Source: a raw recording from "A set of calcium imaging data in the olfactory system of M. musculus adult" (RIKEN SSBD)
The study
Two-photon GCaMP imaging in living adult mice of olfactory sensory neurons, their axon terminals in glomeruli, and mitral/tufted (M/T) cells. The collection compares activity during nasal airflow (natural breathing, artificial sniffing or continuous flow) and during odors at several dilutions.

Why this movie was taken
It is one full-field odor recording, nonanone 1:100 (dilution inferred from the file name), in a tracheotomized mouse, probably with artificial sniffing every 0.6 s. GCaMP3 reports calcium in M/T cells, inferred to be their dendrites in glomeruli. Both panels show the same 509 x 509 µm field. Left: fluorescence in gray. Right: dF/F against the mean of 48-53 s; black no change, red, yellow, white increasing rises (+30, +80, +150% or more), blue and cyan falls (-25, -50%). 88 frames, 0.429 s apart, 3-frame running mean, cover 39.9-77.3 s of an 81 s recording. Odor times were not recorded; onset near 55 s is inferred from other trials in the series. There is no motion or bleaching correction, and single sniffs cannot be resolved; flicker or banding may be aliasing.

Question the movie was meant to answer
Does M/T-cell fluorescence change around the inferred odor time, and if so where, when, in which direction and for how long?

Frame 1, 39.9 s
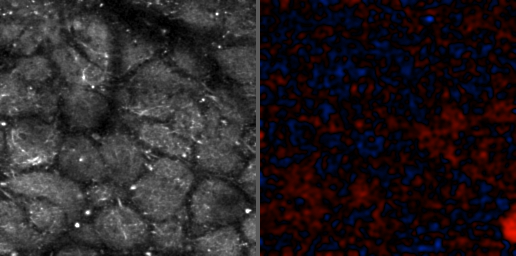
The glomerular layer of the olfactory bulb is at rest here, about 15 s before the inferred odor onset. The GCaMP3-filled tufts of mitral/tufted (M/T) cells, the bulb's output neurons, probably form the rounded domains roughly 60-110 µm across. Each domain is most likely one glomerulus; the dark seams between them would be periglomerular cell bodies, which lack the sensor, and the broader dark band is possibly a blood vessel. Fine bright fibers crossing some domains look like individual dendrites.

From other work, each glomerulus collects axons from sensory neurons expressing one receptor type. Their glutamate depolarizes M/T dendrites and raises calcium, while periglomerular and granule cells inhibit them. Airflow alone can drive some glomeruli, so M/T cells start from an active baseline that nonanone could push up or down, depending on each glomerulus's receptor and inhibition.

Most M/T tufts now sit near their 48-53 s reference level, with only weak, grainy differences. A neighboring cluster of glomeruli is slightly elevated, by about 5%, and one cut off by the edge of the imaged field is clearly higher, by roughly a fifth. That glomerulus probably carries spontaneous or airflow-driven activity that subsides before the reference period, although slow drift or tissue movement could contribute.

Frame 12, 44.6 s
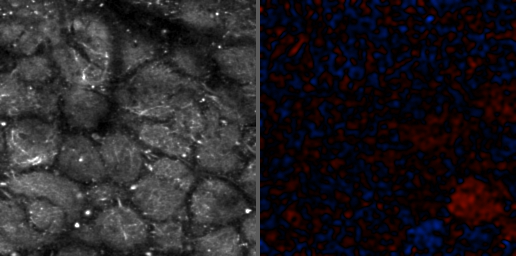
Individual glomeruli are changing activity on their own schedules, about 10 s before the inferred odor onset. The glomerulus at the field edge loses a little over half of its excess M/T calcium by 42 s, then fades slowly. A fall confined to one glomerulus favors real activity over the drift considered earlier. The same glomerulus starts high and declines in a repeat trial of this field, so drive tied to the recording protocol, such as airflow, is likelier than a chance bout.

Its inward neighbor, a round glomerulus, rises weakly near 40.3-40.8 s, subsides, then rises across its whole tuft field within about half a second to roughly 7-10% by 44.6 s. The rise stops at the glomerular border, which fits M/T dendrites acting as one unit. In other work, shared sensory input, gap junctions and glutamate spillover synchronize such tufts. The repeat trial lacks this rise, so it is probably a spontaneous bout, though irregular airflow-driven input is possible.

A smaller glomerulus nearby stays mostly below reference from 40.8 s. It may be inhibited, or simply quiet now and more active at 48-53 s. Most other tufts stay near reference, so any nonanone response must stand out from these local fluctuations.

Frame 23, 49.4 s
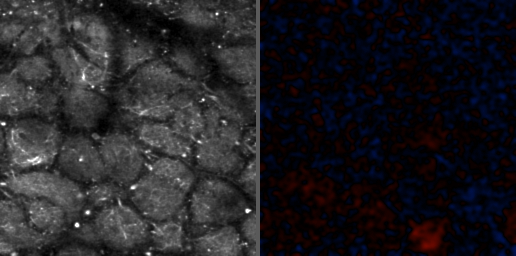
The two neighboring glomeruli now swap states, still before the inferred odor onset. M/T calcium in the larger, round one peaks at 45.1-45.5 s, about 12% above reference, with a weaker rise beside it at the field edge. It halves by 46.3 s, as expected if the burst ends and calcium is cleared from the dendrites. A weaker second rise, to about 5%, crosses the same tufts near 48.1 s and is gone by 48.9 s, so the drive returns briefly.

The smaller glomerulus is lowest, about 12% below reference, at 45.5-45.9 s. It climbs steadily from 46.8 s, crosses reference near 48.7 s and reaches about 8% above by 49.4 s. This bout falls inside the reference window, but it is too short to raise the baseline by more than a few percent and cannot alone create so deep a deficit. Quiet between bouts and real inhibition both remain possible. It also stayed low while its neighbor first faded, giving little support to simple suppression by that neighbor.

A third small glomerulus is weakly raised from 45.9 to 47.6 s. Such staggered bouts suggest local drive within each glomerulus, spontaneous or from airflow.

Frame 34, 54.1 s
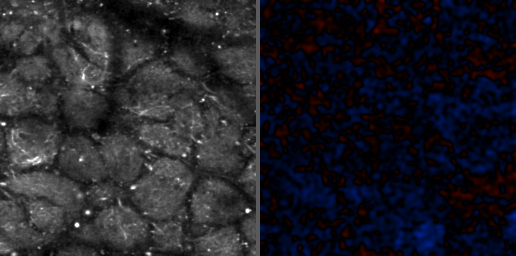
The small glomerulus ends its bout. Its M/T calcium drops by about half between 49.4 and 50.2 s, nears reference by 50.6-51.1 s, and stays below it from 51.5 s to now, by about 3-9%. This probably means firing stopped and the dendrites cleared their calcium. The bout lifted the 48-53 s reference by only a few percent, which explains part of the deficit. The same glomerulus was equally low near 45.5 s, so a low value here belongs to its own fluctuations and should not be read as odor suppression.

The larger, round neighbor dips about 5% across its tufts from 49.8 to 50.6 s, then returns to slightly above reference and remains weakly and patchily raised. Its dip is already full at 49.8 s, while the small glomerulus is still near its peak, so inhibition from that neighbor is possible but unproven; the central glomerulus beside them dips faintly too.

By 54.1 s several other glomeruli sit slightly below reference, perhaps from less shared drive or slow drift in focus. No glomerulus shows a strong rise, so the M/T cells give no sign of an odor response yet.

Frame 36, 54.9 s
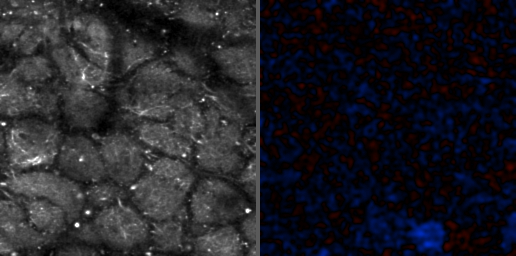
The M/T network is still at its fluctuating baseline as the inferred odor onset arrives, and no glomerulus shows a clear nonanone response yet. The larger, round glomerulus gives up its weak, patchy excess by 54.5 s and settles at or slightly below reference by 54.9 s. Its dendrites have probably lost a little residual drive; so small a change gives no sign of odor-evoked inhibition.

The small glomerulus stays low across its tufts, deepening from about 7% to 11% below reference. That matches the level it reached near 45.5 s, so it is probably in another quiet phase, exaggerated a little because its own bout lies in the reference. The glomerulus at the field edge that was high at the start also sits about 5% low now, which matters for judging any later fall. Near the small one, another glomerulus shows a faint patchy rise by 54.9 s, too weak to separate from local fluctuation.

The mild, widespread deficit among other glomeruli partly lifts, so it was more likely a passing change in shared drive or focus than the start of suppression.

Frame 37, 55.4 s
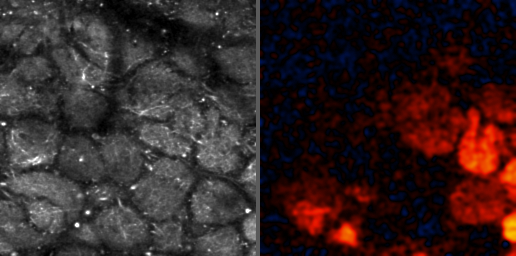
The M/T network now leaves its fluctuating baseline: within one frame of the inferred odor onset, a subset of glomeruli raises dendritic calcium together. This is probably the start of the nonanone response. Two glomeruli cut off by the edge of the imaged field rise most, by roughly 40-50%, and a pear-shaped inner neighbor by about 35%. Larger glomeruli beside it rise more weakly, including the round one beneath it, by about 15%. A separate cluster across the field also switches on, with one small glomerulus near 40%.

The rises fill whole tuft fields and stop at glomerular borders, with quiet glomeruli in between, so tissue movement is unlikely. Sensory axons whose receptors bind nonanone are probably releasing glutamate onto these tufts, with receptor affinity and local inhibition grading the response. Unlike the earlier staggered bouts, separated glomeruli act at once, pointing to a shared nasal stimulus. A repeat trial in the same field switches on the same glomeruli at the same moment, which supports this.

Most remaining glomeruli stay near reference, and the recently quiet small one loses its deficit, so clear suppression is absent. Frame averaging blurs the exact onset and order.

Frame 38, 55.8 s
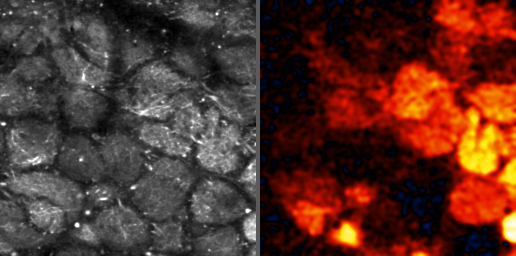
The nonanone response is strengthening and recruiting more glomeruli, each on its own time course. M/T calcium roughly doubles in the pear-shaped glomerulus, to about 75%. The strongest edge glomerulus passes 100%, and the brightest small one across the field nears 90%.

The broad domain beside the pear-shaped glomerulus now splits in two: its outer part, weaker than the inner part at 55.4 s, overtakes it at about 43% versus 36%. These are probably separate glomeruli with different receptor input. The edge glomerulus beside the pear-shaped one rises fourfold, to about 50%, and a pair at the far corner, near reference before, jumps to about 30-35%. One in the distant cluster that started earlier rises only from about 22% to 38%. The three-frame mean stretches every rise, but cannot by itself explain such unequal growth. Receptor affinity, spreading excitation or local inhibition could set these delays.

Several central glomeruli stay near reference, at most slightly below it, so recruitment is broad but selective, with no convincing suppression yet.

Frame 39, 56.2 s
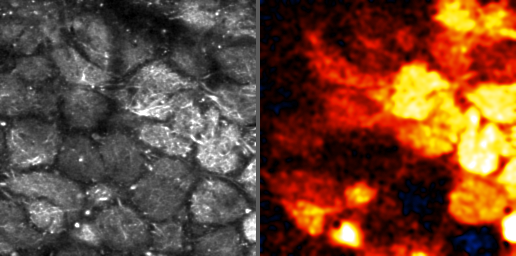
The nonanone response is accelerating in many recruited glomeruli. M/T calcium in the outer part of the broad domain climbs from about 43% to 92%, its inner part from 36% to 65%, and the far-corner pair from about 30% to 65-80%. The pear-shaped glomerulus exceeds 120%, and the strongest edge glomerulus and the brightest small one across the field reach about 130%. Continuing sensory input is probably adding calcium faster than the dendrites clear it. Near that small glomerulus, one neighbor doubles while another gains by less than half, so growth remains glomerulus-specific.

Weaker rises spread beside the broad domain, partly along fiber-like strands. These may be dendrites or low-affinity glomeruli, though scattered light could contribute.

One glomerulus near the strongest edge responder, at reference a second earlier, sinks to about 5% below it, and part of a central one dips faintly. This is the first plausible suppression. Lateral inhibition through periglomerular or granule cells could cause it. In other work, however, suppressed M/T calcium nearly always came with less glutamate release onto the tufts (PMC8059884), so reduced sensory input is at least as likely.

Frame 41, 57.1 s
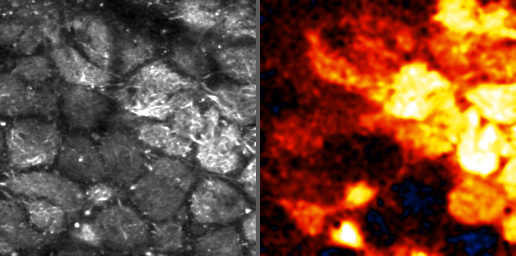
The nonanone response now splits by glomerulus: the strongest M/T tufts level off, some keep gaining calcium, and others already lose it. The outer broad domain peaks near 120% and the pear-shaped glomerulus near 140% at 56.7 s, and both have slipped slightly by 57.1 s. Weaker, later ones still climb: the glomerulus between the field edge and the far-corner pair more than doubles, from about 22% to 50%, and a curved, elongated one goes from about 27% to 43%. Meanwhile the strongest edge responder falls from about 130% to 70%, and one member of the distant cluster loses about a third, although its brightest small neighbor stays near 135%.

A glomerulus inward of the broad domain holds near 30% until 56.7 s, then drops to about 15% by 57.1 s while its bright neighbor stays high. Scattered light alone therefore cannot explain its signal. Input may be fading through receptor adaptation or presynaptic inhibition of sensory terminals, or periglomerular cells may be inhibiting these tufts.

The glomerulus near the strongest edge responder stays about 5% low and the central one dips by 1%, so any suppression is weak. Inhibition and loss of input both remain possible.

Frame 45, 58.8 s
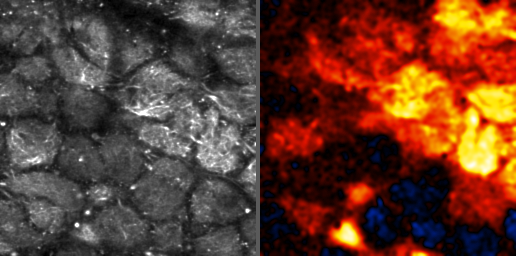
The nonanone response is past its peak and turns into a patchwork of fast and slow decays. The strongest edge responder collapses from about 70% to below reference by 58.4 s. The round glomerulus beneath the pear-shaped one falls from about 55% to 20%, mostly by 58.0 s. The pear-shaped glomerulus still holds near 100%, and the brightest small one across the field loses only about a fifth while its close neighbor halves.

Such unequal decay argues against odor removal alone, since all share the same airflow. Weakly driven sensory terminals may stop releasing glutamate sooner, or local interneurons may cut it off. The edge glomerulus ends about 5% below reference, but it sat equally low just before the odor, so it has only returned to rest and shows no undershoot.

The central glomerulus and the one near the strongest edge responder are about 3-5% below reference and have stayed there for roughly two seconds. Both were at or above reference at onset, so weak suppression is plausible, through lateral inhibition or reduced sensory drive. Two other low tufts nearby are no lower than before the odor. One distant, weakly active glomerulus slightly gains, so a uniform drop in focus or brightness is unlikely.

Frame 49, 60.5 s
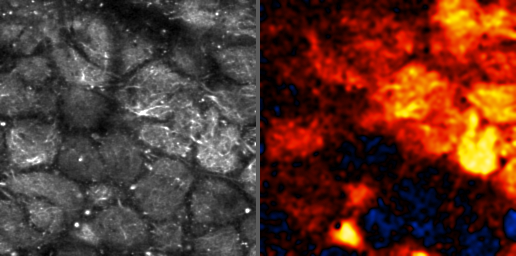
The nonanone response keeps decaying at glomerulus-specific rates. The round glomerulus beneath the pear-shaped one nearly finishes: its M/T calcium falls from about 20% to 9% by 59.7 s, then approaches reference. Over the same interval, the pear-shaped glomerulus slips only from about 100% to 90%, while the outer broad domain goes from about 70% to 53%. GCaMP3 itself can follow a fast stop here: the strongest edge glomerulus lost almost all its signal within about a second after 57.1 s. The long-lasting glomeruli are therefore probably still being driven, by lingering odor, continued sensory input or recurrent excitation among tufts.

A weak glomerulus in the distant cluster holds just above 20%, while the initially strongest edge responder stays slightly below reference. Response size therefore does not predict duration, weakening the earlier idea that weakly driven inputs simply stop sooner.

The central deficit persists at only 2-3%, and a neighboring tuft field sits about 4-5% low, close to its pre-odor level. Sustained suppression by inhibition or reduced drive remains plausible in the central glomerulus, though it is small enough for slow drift to contribute.

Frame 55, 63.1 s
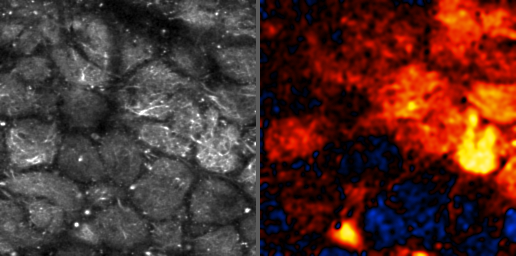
The nonanone response keeps fading slowly, while a few glomeruli still look actively driven. The pear-shaped glomerulus holds between about 80% and 95%, about eight seconds after onset, and the brightest small one across the field fades from about 95% to 80%. M/T calcium in the broad domain and far-corner pair slips gradually, by perhaps a fifth to a third. Lingering odor or persistent sensory firing probably sustains the strong tufts, since such a plateau outlasts GCaMP3's own decay.

The round glomerulus beneath the pear-shaped one, which had nearly finished responding, rises again to about 10% across its tufts at 61.4-61.8 s, then falls back to near reference by 63.1 s. This brief, border-limited rise resembles the pre-odor bouts and is absent at this time in a repeat trial, so irregular local drive may be resuming; release from inhibition is less likely.

The small glomerulus next to the brightest small one loses roughly half its signal. The central deficit stays near 3%, while a tuft field on the other side of the brightest small glomerulus deepens to about 8%. Weak suppression remains plausible, but faint deficits now also appear in distant, weakly active tissue, so slow drift could contribute.

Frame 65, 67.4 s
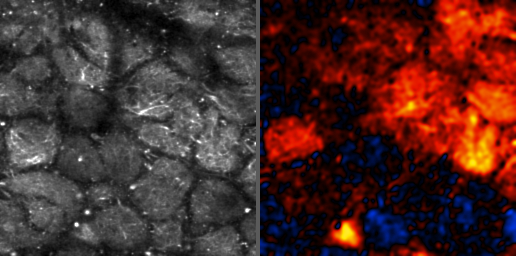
The longest-lasting nonanone responders are now losing their plateau, about 12 seconds after the inferred onset. The pear-shaped glomerulus holds near 80-85% until 66.1 s, then falls across its tufts to about 57% by 67.4 s. The separate edge glomerulus beside it weakens over the same second, from about 60% to 43%. A square glomerulus across the field holds near 24%, and the brightest small one stays near 70%, so a uniform loss of focus or brightness is unlikely.

The drop is only partial, so these M/T cells are probably firing less rather than stopping: with no drive at all, GCaMP3 signal should fall further. Sensory input may be waning in both as odor clears or receptors adapt, or recurrent excitation may be weakening.

Low calcium persists beside the brightest small glomerulus, at roughly 8% below reference. The central glomerulus, about 3% low through the plateau, returns to reference by 67.4 s. Elsewhere the deficit spreads by 66.6 s but is shallower and patchier at 67.4 s, so drift or shared airflow drive remains as plausible there as lateral inhibition.

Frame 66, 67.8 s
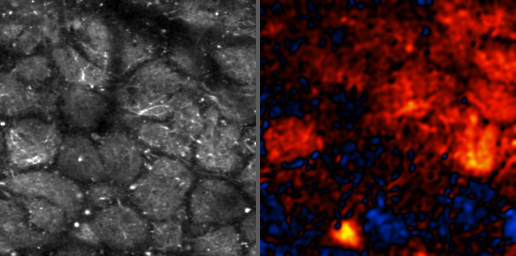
The nonanone response now shuts down in several glomeruli together, faster than at any point in the earlier plateau. M/T calcium in the edge glomerulus beside the pear-shaped one falls from about 43% to 27%, the pear-shaped one drops from 57% to 43%, and the far-corner pair and the fiber-crossed outer broad domain also lose about a third. A near-simultaneous fall in separate tufts suggests that a shared drive is waning, perhaps because odor is leaving the nose; a repeat trial shuts down at the same moment, as a timed stimulus would. Loss this quick approaches GCaMP3's own decay, so the partial drop at 67.4 s may have been the start of shutdown rather than firing settling at a lower rate.

The glomerulus between the edge one and the far-corner pair holds near 25%, and the brightest small one across the field barely fades, so a uniform loss of focus is unlikely. Their input or recurrent excitation probably lasts longer. Low calcium beside that small glomerulus persists, but the central glomerulus edges just above reference.

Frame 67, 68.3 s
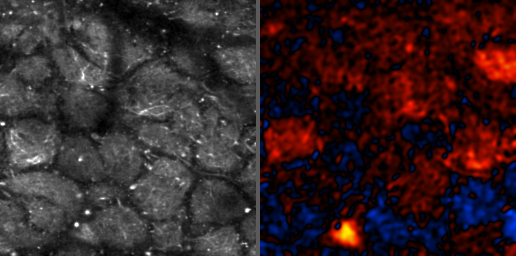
The shared shutdown of the nonanone response continues, leaving only a few glomeruli clearly active. M/T calcium in the pear-shaped glomerulus more than halves, from about 43% to 18%, with its base still higher. The edge glomerulus beside it falls from 27% to about 6%, and the far-corner pair and the outer broad domain roughly halve. Firing has probably fallen sharply or stopped in these tufts, with the remaining signal being calcium still to be cleared, as expected if odor is leaving the nose.

The glomerulus between the edge one and the far-corner pair stays near 27%, and the brightest small one barely fades, so their drive still outlasts the rest.

The inner broad domain slips to reference and patchily below. The central glomerulus below it instead gains to about 7%, and the one near the strongest edge responder to about 5%. These are the two that sat weakly low through the response, and both turn upward in the repeat trial too, so release from inhibition, or the return of sensory drive that odor had reduced, is more likely than chance bouts. The round glomerulus beneath the pear-shaped one deepens to about 8% low instead, so inhibition or reduced drive may persist there.

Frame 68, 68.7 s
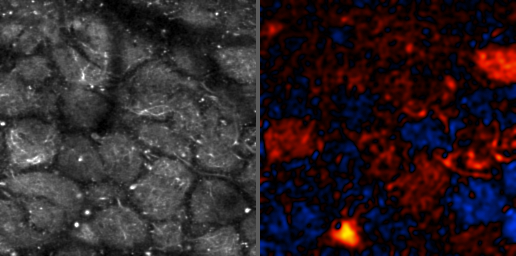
The M/T tufts that shut down together are now nearly cleared of calcium, and some overshoot into low activity. The pear-shaped glomerulus falls from about 18% to 10%, leaving signal mainly in thin strands along its base and margin. These may be thicker dendrites, which clear calcium more slowly, although a slight tissue shift could exaggerate bright fibers. The outer broad domain also fades toward reference.

The edge glomerulus beside the pear-shaped one passes to just below reference, the inner broad domain to about 6% below, and a strong early responder at the field edge beneath it to about 10% below. Calcium clearance alone would stop at baseline, so their resting drive has probably dropped too, through lingering inhibition or weak sensory input after the odor.

The central glomerulus and the one near the strongest edge responder hold their gains of about 6-8%, and another quiet glomerulus beyond the central one joins them at about 7%. Tufts that had been low or quiet thus rise as responders sink, which fits release from inhibition or returning airflow drive and makes uniform drift unlikely.

The glomerulus between the edge one and the far-corner pair and the brightest small one still hold, so their drive persists.

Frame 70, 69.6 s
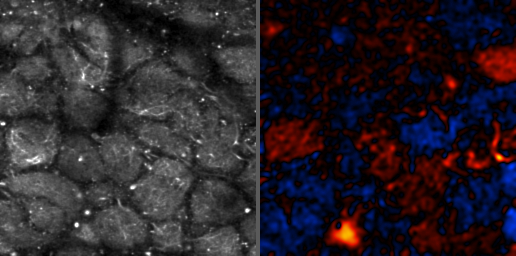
The M/T network moves past the nonanone response into a low state, and one of the last holdouts begins to fail. Between the edge glomerulus and the far-corner pair, the persistent glomerulus keeps most of its M/T calcium until 69.1 s, then dims across its tufts to about 17% by 69.6 s. Its drive is probably waning, roughly two seconds after its neighbors began their rapid shutdown. The far-corner pair slips about 4% below reference, and the outer broad domain reaches baseline. The brightest small glomerulus fades from about 62% to 53%.

The round glomerulus beneath the pear-shaped one moves the other way, its deficit becoming shallower and patchier. Release from lateral inhibition could explain this, although the inner broad domain sinks to about 9% low. The central glomerulus keeps a gain of about 6%, and the small glomerulus that was active before the odor rises to about 8%. Elsewhere the deficit spreads, so reduced shared drive or slow drift remains possible.

In the pear-shaped glomerulus most tufts sit near reference, while one bright fiber spot intensifies as the strand along its base fades. A slight tissue or focus shift fits this better than slow dendritic clearance alone.

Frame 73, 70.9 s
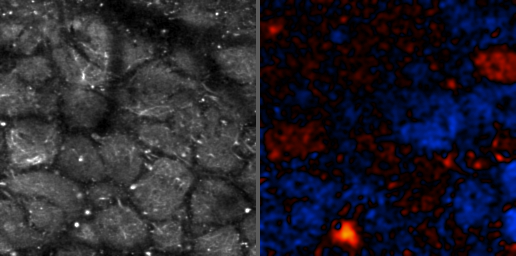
The M/T network sinks further below its pre-odor level while the last nonanone responders weaken unevenly. The inner broad domain deepens to roughly 12% below reference, and from 70.4 s a shallower deficit joins it to the edge glomerulus, covering part of the outer broad domain and the upper pear-shaped one. Clearance alone cannot take calcium below baseline, so these tufts have probably lost resting drive, through lingering inhibition or weak airflow input. The deficit concentrates in tufts that responded strongly, while non-responding tissue stays within about 2% of reference, so drift is at most part of it.

The round glomerulus beneath the pear-shaped one becomes more continuously low again, so its earlier lift was probably not lasting release from inhibition. The central glomerulus's gain shrinks to about 2%, so that upswing was brief.

The holdout between the edge glomerulus and far-corner pair falls to about 9-10% at 70.0-70.4 s, then recovers to about 12%: its decline has paused, not run to shutdown. The square glomerulus across the field slips to about 7%, and the brightest small one fades to about 43%. The strand along the pear-shaped glomerulus's margin dims, consistent with clearance or a small tissue shift.

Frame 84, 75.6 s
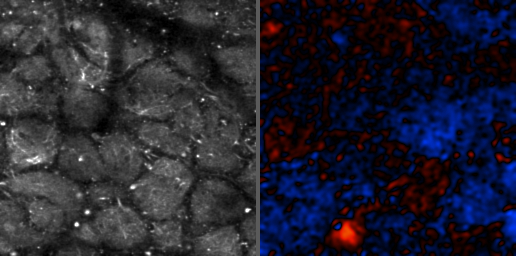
Most of the remaining nonanone response now ends: the holdout between the edge glomerulus and the far-corner pair finally shuts down. Its M/T calcium holds near 10-15% through 73.4 s, then falls to about 3% by 74.7 s and reference by 75.2-75.6 s. A plateau followed by a drop within a second or two suggests sustained drive that stopped, rather than slow clearance. The brightest small glomerulus slips from about 43% to 32% and is now the only strong responder; the square one fades to about 3%.

Local bouts appear to be resuming. The small glomerulus that was active before the odor reaches about 7% at 73.4-73.9 s and largely fades by 74.7 s, as the central glomerulus gains weakly. Such staggering resembles the pre-odor activity.

The inner broad domain stays about 12% below reference, seven seconds after its undershoot began. Lingering inhibition or reduced airflow drive could hold it down. Tissue that did not respond remains within about 2% of reference, and the repeat trial shows the same undershoot in the same tufts, so drift is an unlikely main cause.

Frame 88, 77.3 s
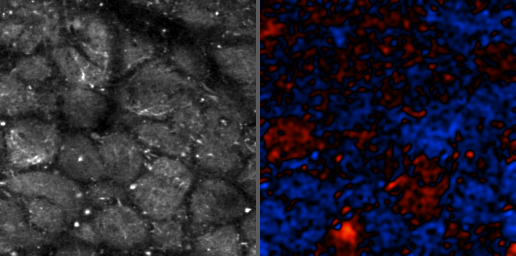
The M/T network ends the movie with weak, selective activity returning against a low background. The central glomerulus dips at 75.6-76.0 s, then gains across its tufts to about 7% by 77.3 s. The square glomerulus also recovers to about 7%, so its earlier fade was not a final shutdown. Both rise from 76.4 s while tissue between them stays low, so shared airflow could be driving them, or separate local bouts could coincide. Brightening fibers suggest a small focus shift may contribute.

The brightest small glomerulus slips to about 30%, still driven some 22 seconds after the inferred onset, probably by lingering odor or persistent sensory firing. The inner broad domain remains roughly 12% low, and a low glomerulus at the field edge becomes slightly shallower. Inhibition may be lifting at that edge, but drift cannot be excluded for so small a change.

Overall, nonanone probably evoked selective M/T excitation lasting from about three to over twenty seconds; suppression during the odor was weak, and its mechanism remains uncertain.

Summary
In the olfactory bulb, each glomerulus receives axons from sensory neurons sharing one receptor type. Their glutamate excites M/T dendrites, while local interneurons can limit the response. From 39.9 to 54.9 s, individual glomeruli had brief, staggered M/T calcium bouts of about 5-12%, probably spontaneous or airflow-driven. At 55.4 s, separated glomeruli rose together, and more joined over the next second. The strongest averaged about 130-140%, most peaking at 56.7 s.

Decay then differed between glomeruli. The strongest edge responder returned to its pre-odor level by 58.8 s, while the pear-shaped glomerulus stayed near 80-85% until about 66 s. Several tufts shut down between 67.4 and 68.7 s, one holdout only by about 75 s, and a small glomerulus was still about 30% up at 77.3 s. Sustained drive probably maintained these plateaus. As the main response ended, several quiet or weakly low glomeruli rose about 5-8%, while former responders sank below reference.

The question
The movie largely answers this. M/T fluorescence clearly increases around the inferred odor time, in selected glomeruli: the pear-shaped group and its neighbors at the field edge, the far corner, the broad domain and a distant cluster. The rise begins by 55.4 s, peaks near 56.7 s, and lasts from about three to over twenty seconds (55.4, 60.5, 68.3 and 77.3 s, against 39.9 s). A repeat trial shows the same glomeruli, onset and shutdown near 68 s, so timed odor delivery of about 12-13 s is likely.

Decreases during the response are only about 2-9% (60.5 s), and some glomeruli were equally low before it. After shutdown, several strong responders sit 5-15% low (70.9, 77.3 s) while non-responding tissue stays within about 2%, so drift or bleaching is not the main cause. Without recorded odor times or a blank trial, this movie cannot establish true latency, nonanone as the cause, or inhibition.

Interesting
1. Some responders undershoot. The inner broad domain and an edge glomerulus reach about 12-15% below reference after 68.7 s, and do so again in the repeat. Interneuron inhibition or loss of resting input could cause it. In other work suppressed M/T calcium usually came with less glutamate input (PMC8059884). The undershoot is fairly certain, the cause is not. Test: repeat trials with local GABA receptor block, and image sensory terminals in the same glomeruli.

2. Response onset and duration differ independently. The far-corner holdout is quiet at 55.4 s yet outlasts most, while the brightest small glomerulus starts early and lasts longest. Receptor affinity or local recurrent excitation could explain this. I am confident of the difference, unsure of its source. Test: vary concentration and odor duration while measuring odor in the nose.

3. The central glomerulus, inward of and below the pear-shaped one, is about 3% low at 60.5 s, then about 7-8% up at 68.3-68.7 s; one near the strongest edge responder does the same. The repeat shows both, so rebound at response end is likelier than a spontaneous bout, but the changes are small and the mechanism unknown. Test: compare many odor and blank trials with focus tracking.

